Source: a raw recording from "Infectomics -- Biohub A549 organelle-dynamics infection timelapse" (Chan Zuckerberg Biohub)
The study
Live A549 human lung adenocarcinoma cells carrying fluorescent reporters are imaged in 3D over time on the Mantis label-free and light-sheet microscope, uninfected or infected with dengue or Zika virus (each MOI 5). With this marker, 81 fields were filmed per condition, one well each; fields of a well can overlap and are not independent replicates.

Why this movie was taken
It is one field of the uninfected control, with no virus or vehicle added. Left: fluorescence, green = CAAX-mScarlet (plasma membrane), magenta = H2B-IFP (nucleus). Right: label-free phase of the same field, one plane. There are 11 frames, 120 min apart, from 5 h to 25 h after the other wells were infected (taking the archive's "hours post perturbation" as the first frame); 0.260 µm per pixel. Fluorescence is a projection that may not span the whole cell depth, reduced in size, shown with gamma 0.7 and fixed contrast; the brightest parts can saturate. Bleaching, drift and focus are not corrected. The field was not chosen for what it shows and may be uneventful.

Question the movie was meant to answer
How do the membranes, nuclei and general appearance of uninfected A549 cells behave over these 20 h, as a reference for the infected wells?

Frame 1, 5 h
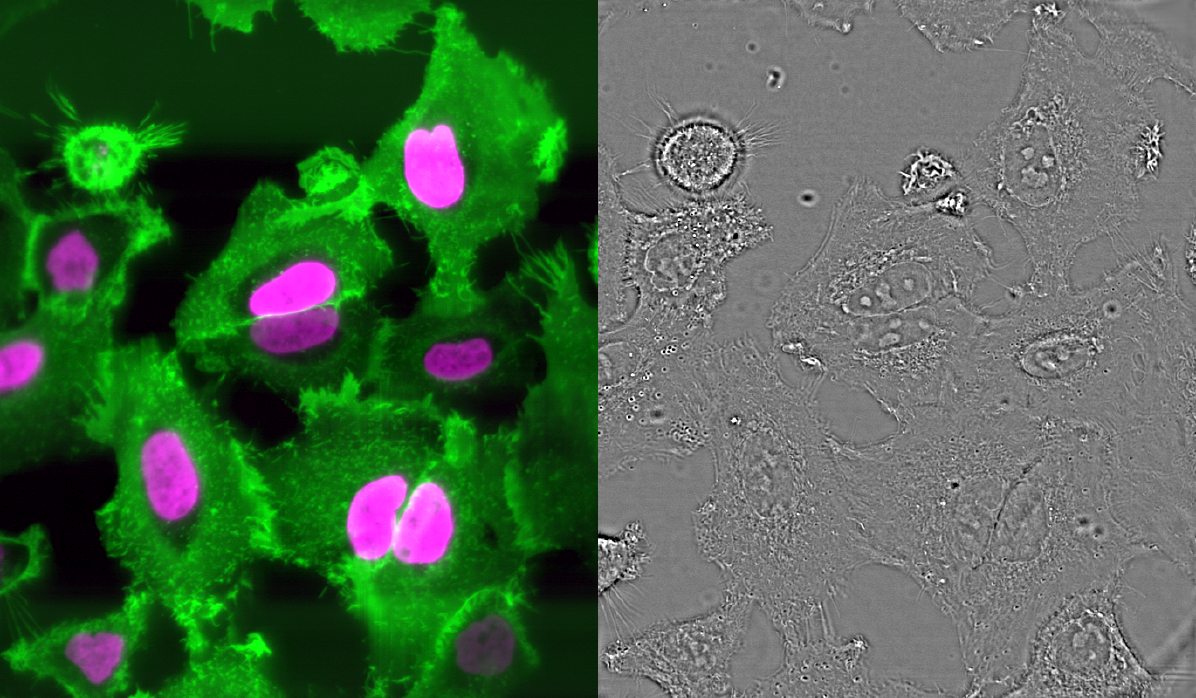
These are A549 cells, a lung adenocarcinoma line with alveolar type II-like features, growing as a flat, still incomplete layer. CAAX-mScarlet is held by its lipid tail mainly on the inner face of the plasma membrane, so it reports cell edges, surface protrusions and contacts. H2B-IFP is built into chromatin and reports nuclear shape, division and death. Uninfected cells should crawl, ruffle, divide and gradually fill gaps; the movie sets that baseline, including background death, against which dengue or Zika effects can be judged.

At 5 h most cells are well spread and in interphase, with smooth oval nuclei and, in phase, distinct nucleoli surrounded by granular cytoplasm. Membrane-rich ruffles and fine spikes line their free edges, and short bright dots and rods on their surfaces are probably microvilli. H2B-IFP varies widely between cells, probably from uneven reporter expression. Two neighbouring pairs press their nuclei against a shared membrane line. The bright pair could be sisters, but not newborn ones, since their nuclei are among the largest here; both are saturated, so matching brightness proves little. The unequal pair probably is not, since sisters should inherit similar H2B.

One cell is rounded, with radiating fibres that may be retraction fibres. It shows only small, faint H2B-IFP flecks, not the bright, condensed mass expected of a labelled mitotic cell, so it may be dying, poorly attached or a weak expressor in mitosis; later frames may tell.

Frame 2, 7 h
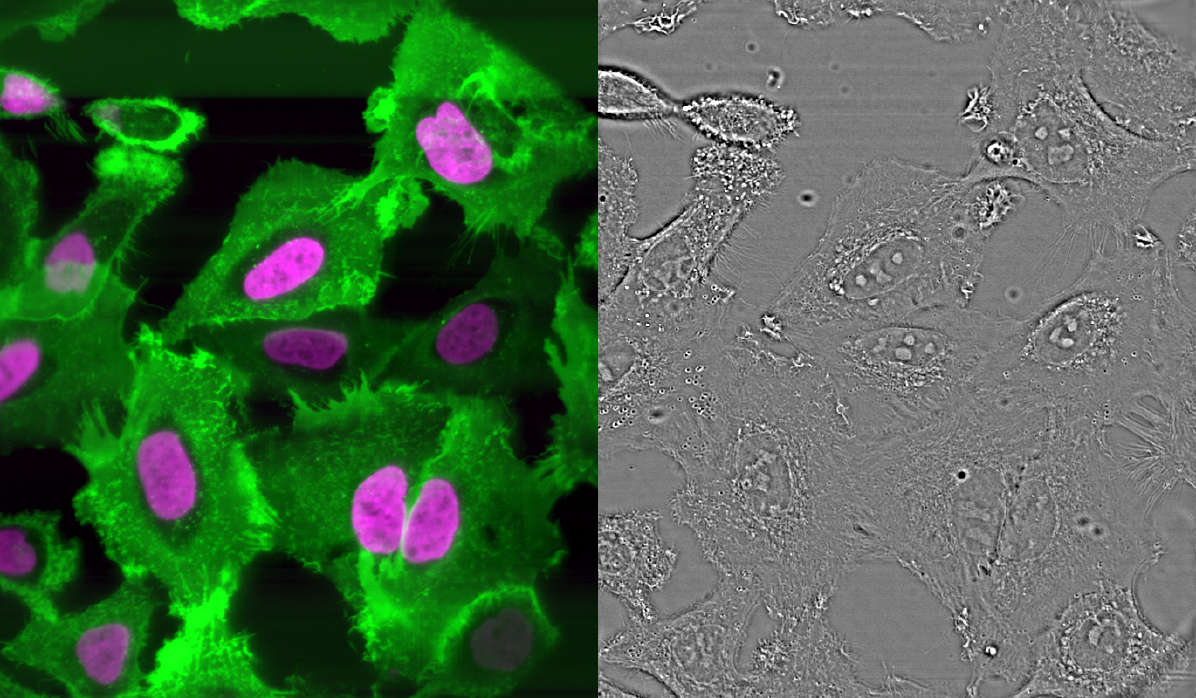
The rounded cell has probably finished dividing. Where it stood with its radiating fibres, two lens-shaped cells now lie end to end, joined by a narrow neck in phase, as daughters joined by an intercellular bridge would be while they respread. The evidence is not clean: one has a bright H2B-IFP nucleus and the other only a faint patch, whereas sisters should match. The fluorescence may have missed chromatin lying higher in these tall cells, so weak H2B was poor evidence against mitosis at 5 h; a neighbour crawling in remains possible.

The other cells are moving while keeping contact. The unequal pair has drawn its nuclei apart on either side of a persisting membrane boundary, confirming two separate cells, while the evenly labelled pair stays tightly apposed. The gap below the unequal pair has largely closed as the bordering cells spread, probably by actin-driven protrusion, though other gaps remain. Some H2B-IFP signals are dimmer, which bleaching could explain.

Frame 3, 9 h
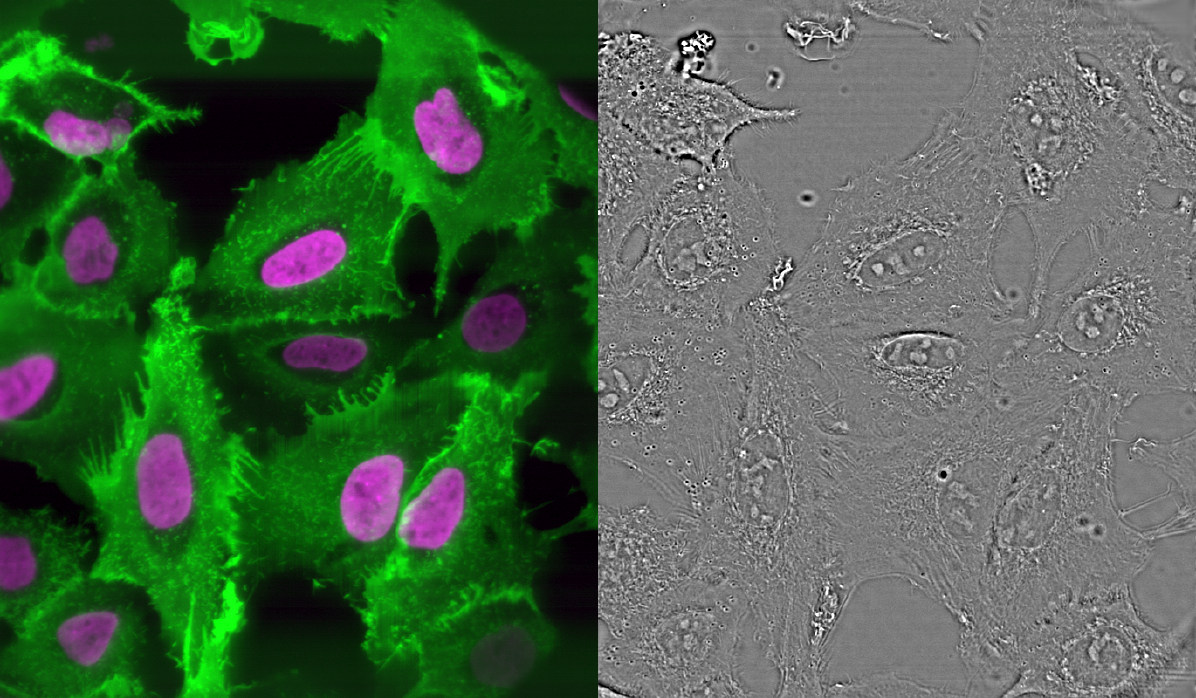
The probable daughter nearest the gap has respread: a flat, angular cell with a pointed, spiky process now occupies the site of the two lens-shaped cells, and their narrow neck is no longer visible. Its bright H2B-IFP nucleus, beside one or two small, fainter bodies, supports the idea that chromatin was missed at 7 h, if this is the same cell. Those bodies may be micronuclei or nuclear lobes from missegregated chromosomes, plausible in aneuploid A549 cells. The other daughter cannot be identified, so it may have left the field, or the two may have rejoined. Nearby faint H2B-positive specks and clustered vesicles in phase could be debris from a dead cell.

Elsewhere cells keep remodelling. The lower-left cell has narrowed, leaving spikes along both flanks, probably retraction fibres. The cell below the respread one has lost its ruffled end and broadened. The evenly labelled pair remains in contact, but its nuclei are splaying apart. Small gaps open as others close, yet the cells still gain ground: bare substrate falls from roughly 9% to 7% of the field.

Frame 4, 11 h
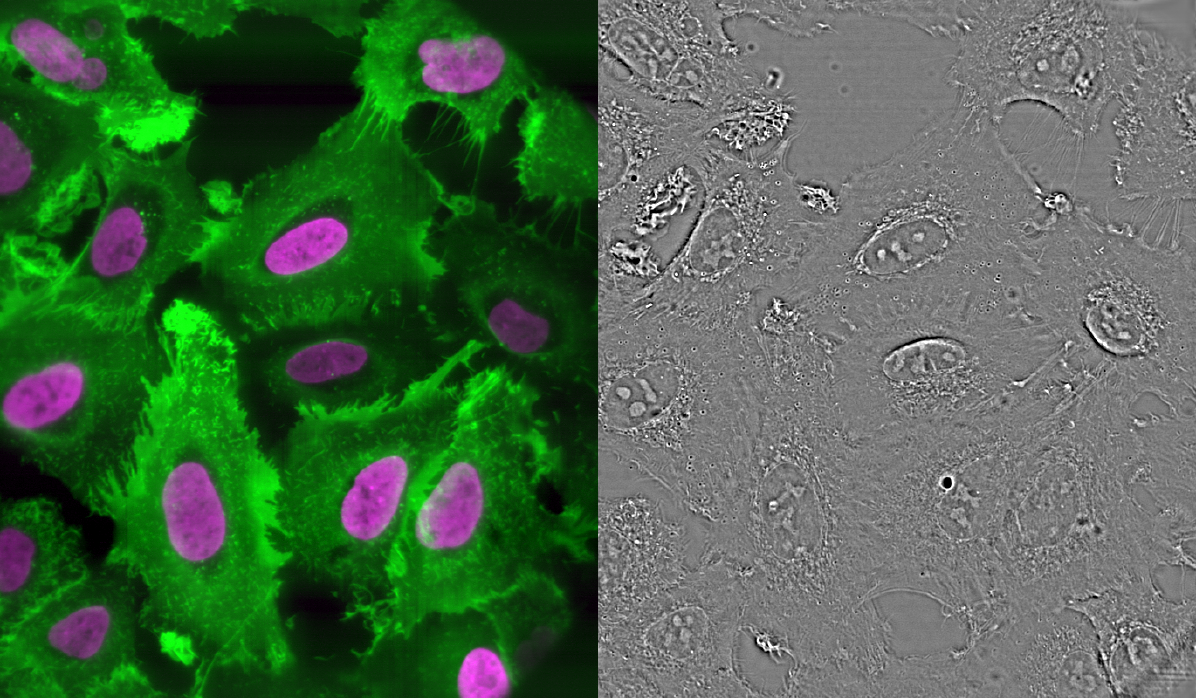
Cell migration dominates this interval, with neighbours stretching and loosening their contacts; no clear mitosis or death is visible. The upper-right cell has moved away from its neighbours by more than a nuclear width, and its notched nucleus has turned and looks more folded. Thin CAAX-mScarlet threads now span the gap behind it, probably retraction fibres held by old adhesions. The lower-left cell has reversed its earlier narrowing: its lower tail is gone and its body has broadened, while its upper tip stays densely ruffled.

The probable daughter at upper left has withdrawn its pointed process and gathered a thick, ruffled end. If this is the same cell, the smaller H2B-IFP body persisting beside its nucleus favours a micronucleus or nuclear lobe over passing debris.

The central cell's sharp lower border has broken into short rods and folds, probably because it now overlaps its dimmer neighbour. A brightly labelled cell has entered at the bottom, so cell number here also reflects traffic across the field edge.

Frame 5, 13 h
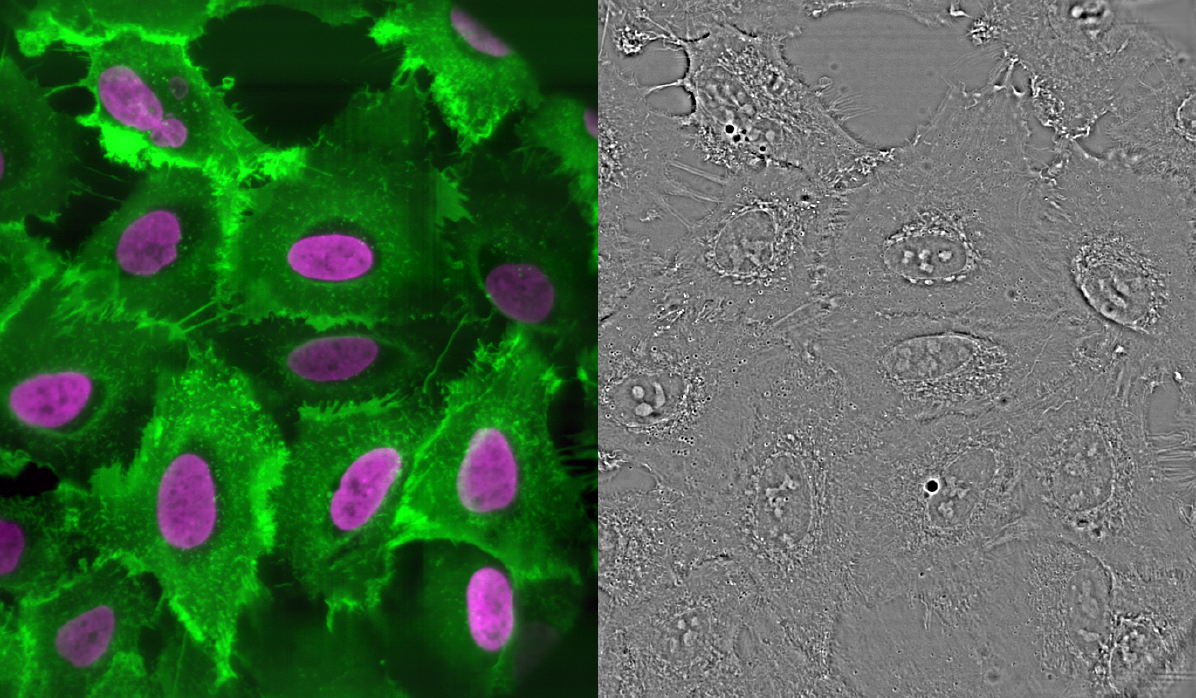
The layer is tightening in its centre as neighbours meet. The central cell and its left-hand neighbour have closed the gap between them, and their edges now form a spiky, CAAX-rich ridge, probably interlocking protrusions at a young contact. The ridge also reaches the probable daughter at upper left, whose ruffled membrane now spreads along its lower side. The central cell's lower edge is again a continuous fringe, so the overlap suggested at 11 h was probably temporary.

In the probable daughter, a narrow H2B-positive neck joins the larger small body to the main nucleus, favouring a nuclear lobe; the fainter, separate round body still fits a micronucleus. Either could follow missegregation, though in HeLa cells nuclear buds also arise by protrusion of an interphase nucleus [PMC2851613].

The lower-left cell has lost its dense apical ruffle and tapers to fine threads. The evenly labelled pair's nuclei have separated further across a clear membrane boundary. The cell entering from below has advanced, and the bottom gap has closed, while another has opened at upper left. No mitosis or death is evident.

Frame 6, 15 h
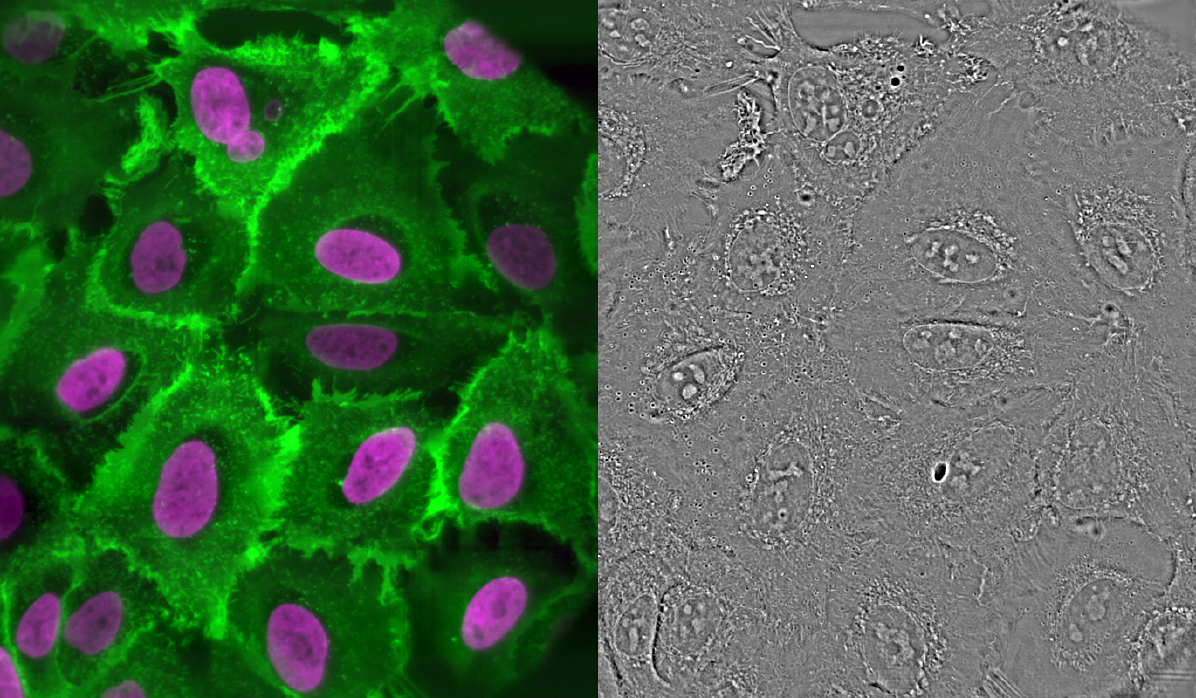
The cells are turning loose neighbour contacts into a nearly continuous layer, mainly by migration and spreading. The probable daughter has crawled inward by more than a nuclear width, about 25 µm, and it and the central cell have filled most of the gap between them. The CAAX-rich ridge beside the central cell's left-hand neighbour has narrowed into a sharper border, and that neighbour has swapped its lower spikes for a bright seam with the cell below. The contacts are probably maturing, though no junction protein is labelled. The ruffled strip in the daughter's wake could be a neighbour's edge or membrane left behind.

The H2B-positive lobe and separate small body travelled with the daughter's nucleus, strengthening the case that both are intracellular; the lobe remains attached.

A well-spread cell now fills the bottom centre, probably having entered from outside. At lower left, a second nucleus has appeared beside the one already there. The resident nucleus has kept its size and H2B-IFP level, and the new one is brighter, so this is an arrival from the field edge rather than a division. No mitotic figure or death is visible.

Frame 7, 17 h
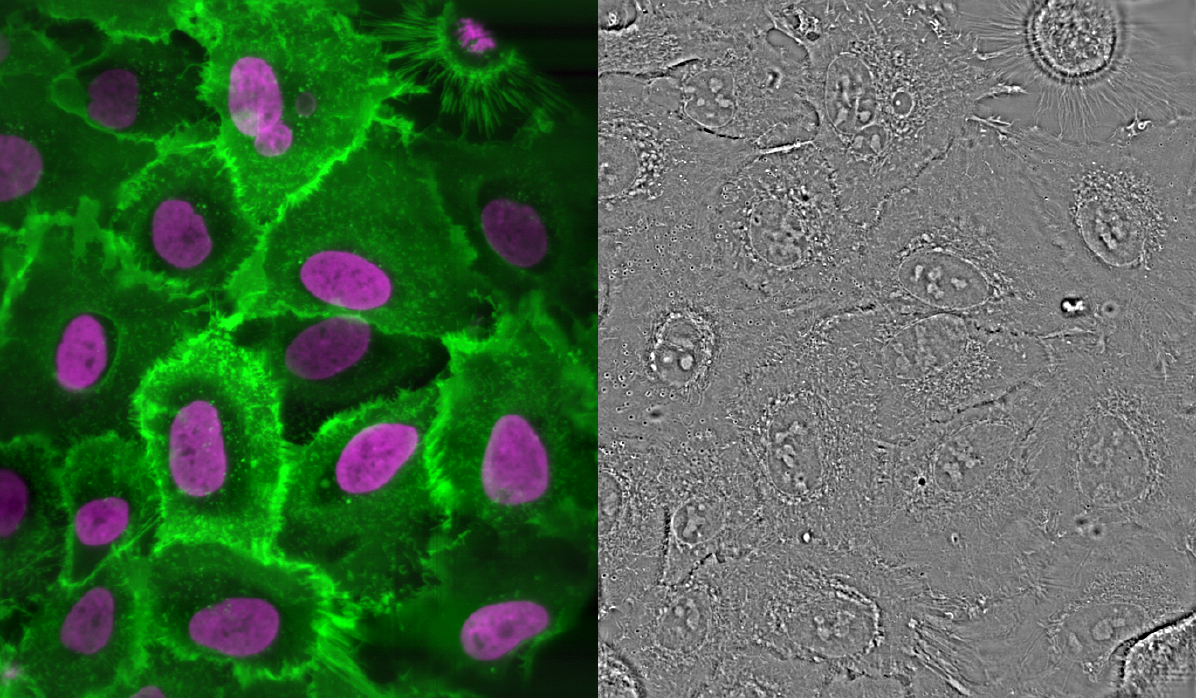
The cell at upper right has probably entered mitosis. At 15 h it was flat, with a large oval nucleus; now it is a sphere ringed by radiating CAAX-mScarlet fibres, and its H2B-IFP is condensed into a small, irregular clump with short, rod-like projections, as expected of condensed chromosomes. In other cells, mitotic rounding combines partial loss of substrate adhesion with cortical tension and osmotic pressure, leaving retraction fibres at old adhesion sites. Adhesion loss alone can also round a cell and leave such fibres [PMC10165398], so the chromatin is the stronger evidence here, and the smooth, unblebbed outline argues against apoptosis. The stage is unclear because the projection may miss chromatin in so tall a cell. Its resemblance to the rounded cell at 5 h strengthens that earlier mitotic reading.

Elsewhere the layer keeps rearranging. A weakly labelled cell has moved into the upper-left gap. The lower-left cell has drawn in its flanks to a compact column with a dense, spiky rim, while the bottom-centre cell has turned and trails long fibres. The unequal pair's nuclei touch across their boundary again. The probable daughter keeps both its nuclear lobe and its separate small body.

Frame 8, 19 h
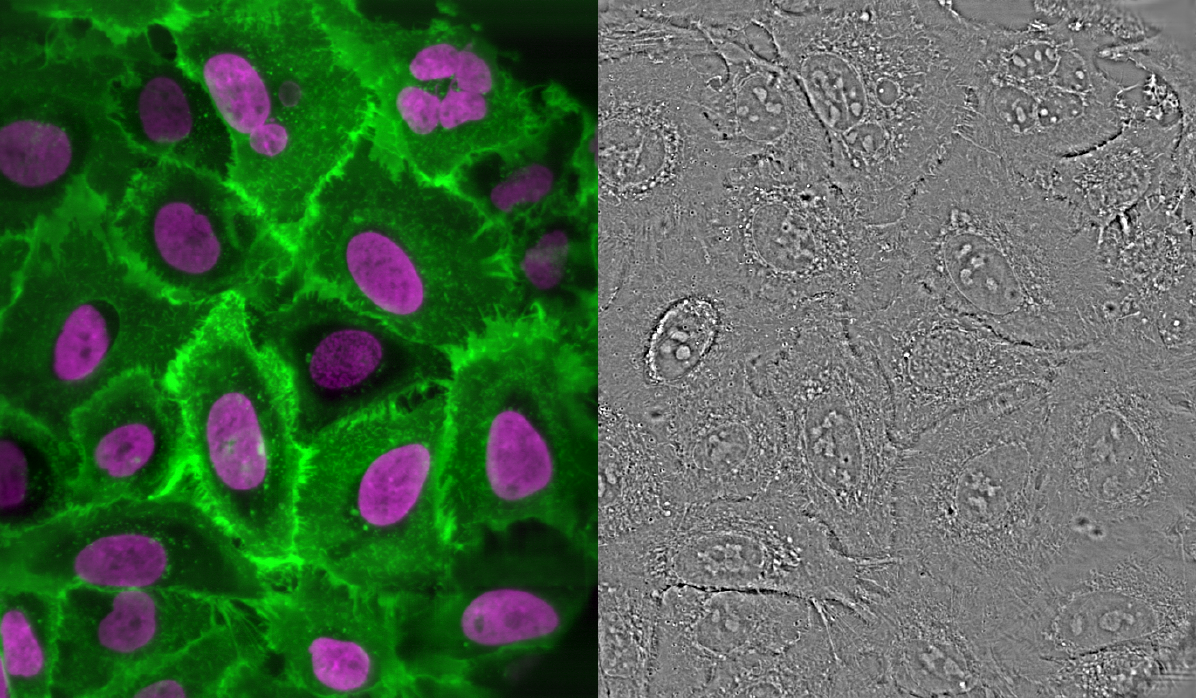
The rounded cell has probably left mitosis without separating its chromatin cleanly. At its site a respread cell, its radiating fibres gone, carries bright H2B-IFP lobes clustered around a gap, and phase shows nucleoli within them, so interphase nuclei have reformed. Mitotic slippage, multipolar segregation or failed cytokinesis could each produce this; the 2 h interval hides which, and two closely apposed daughters remain possible. Its survival argues against the apoptotic reading of the rounding.

Just below it, two smaller, similarly dim nuclei flank the site where one oval nucleus lay at 17 h, so that cell probably divided between frames, although arrivals from the edge could also explain them. In the unequal pair, the dimmer nucleus has pulled away, and its chromatin looks finely granular and more compact, possibly early prophase.

Migration continues: the compact column cell has become a spiky diamond as its smaller left neighbour spreads beside it, and the fibre-trailing bottom cell has moved left. The probable daughter keeps its lobe and separate body.

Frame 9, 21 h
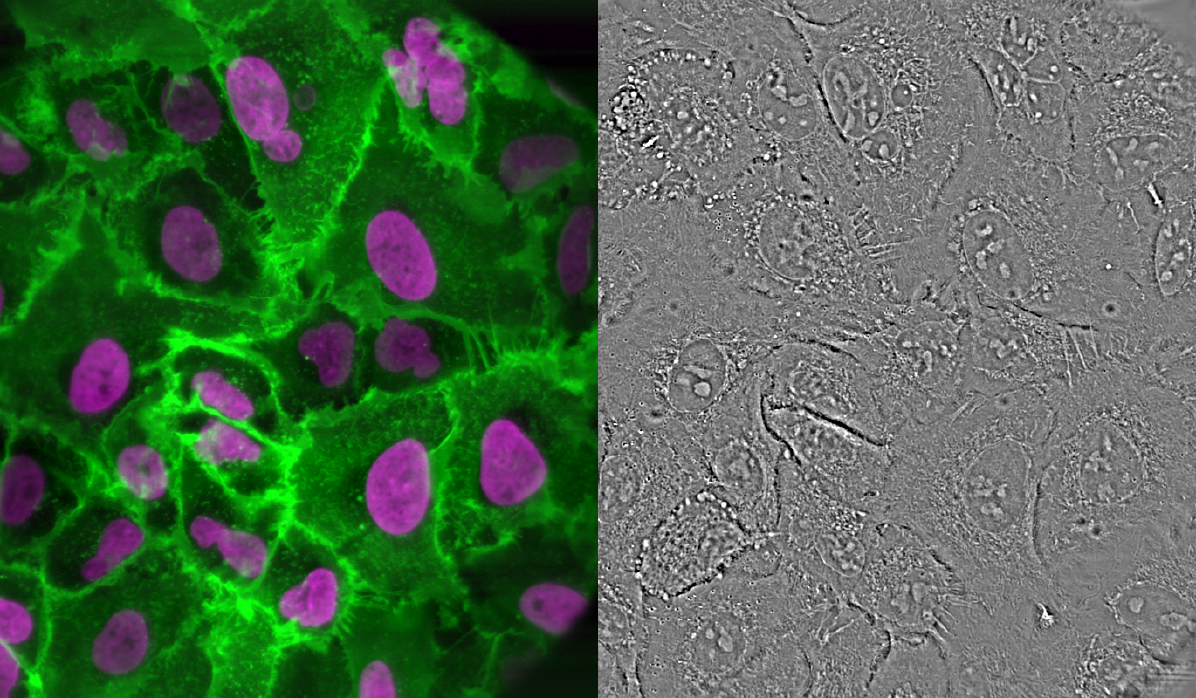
At least two cells have probably divided since 19 h, turning part of the layer into a patch of young daughters. The dimmer cell of the unequal pair has been replaced by two similarly dim, lobed nuclei side by side with a faint membrane boundary between them, which supports the prophase reading of its granular chromatin. The spiky diamond cell has given way to two smaller, matched nuclei facing each other across a CAAX-rich border, a thick edge in phase, as expected of sisters after cytokinesis. No mitotic figure was caught, so both completed division within 2 h. At the upper-left edge, one large nucleus has given way to two smaller ones of matching H2B-IFP level, in thick, bead-rimmed cells with a seam between them in phase, probably another division, although one is cut by the field edge. At lower left, two elongated nuclei lie where one oval nucleus was, but their H2B is unequal, so a further division is only possible.

Such lobing can be a passing feature of newly reformed nuclei, so shape alone is weak evidence of missegregation. The cluster at upper right nevertheless remains multilobed, its lobes now packed into a chain without a clear membrane between them, favouring one multilobed or multinucleate cell over two daughters. The earlier probable daughter keeps its lobe and separate body.

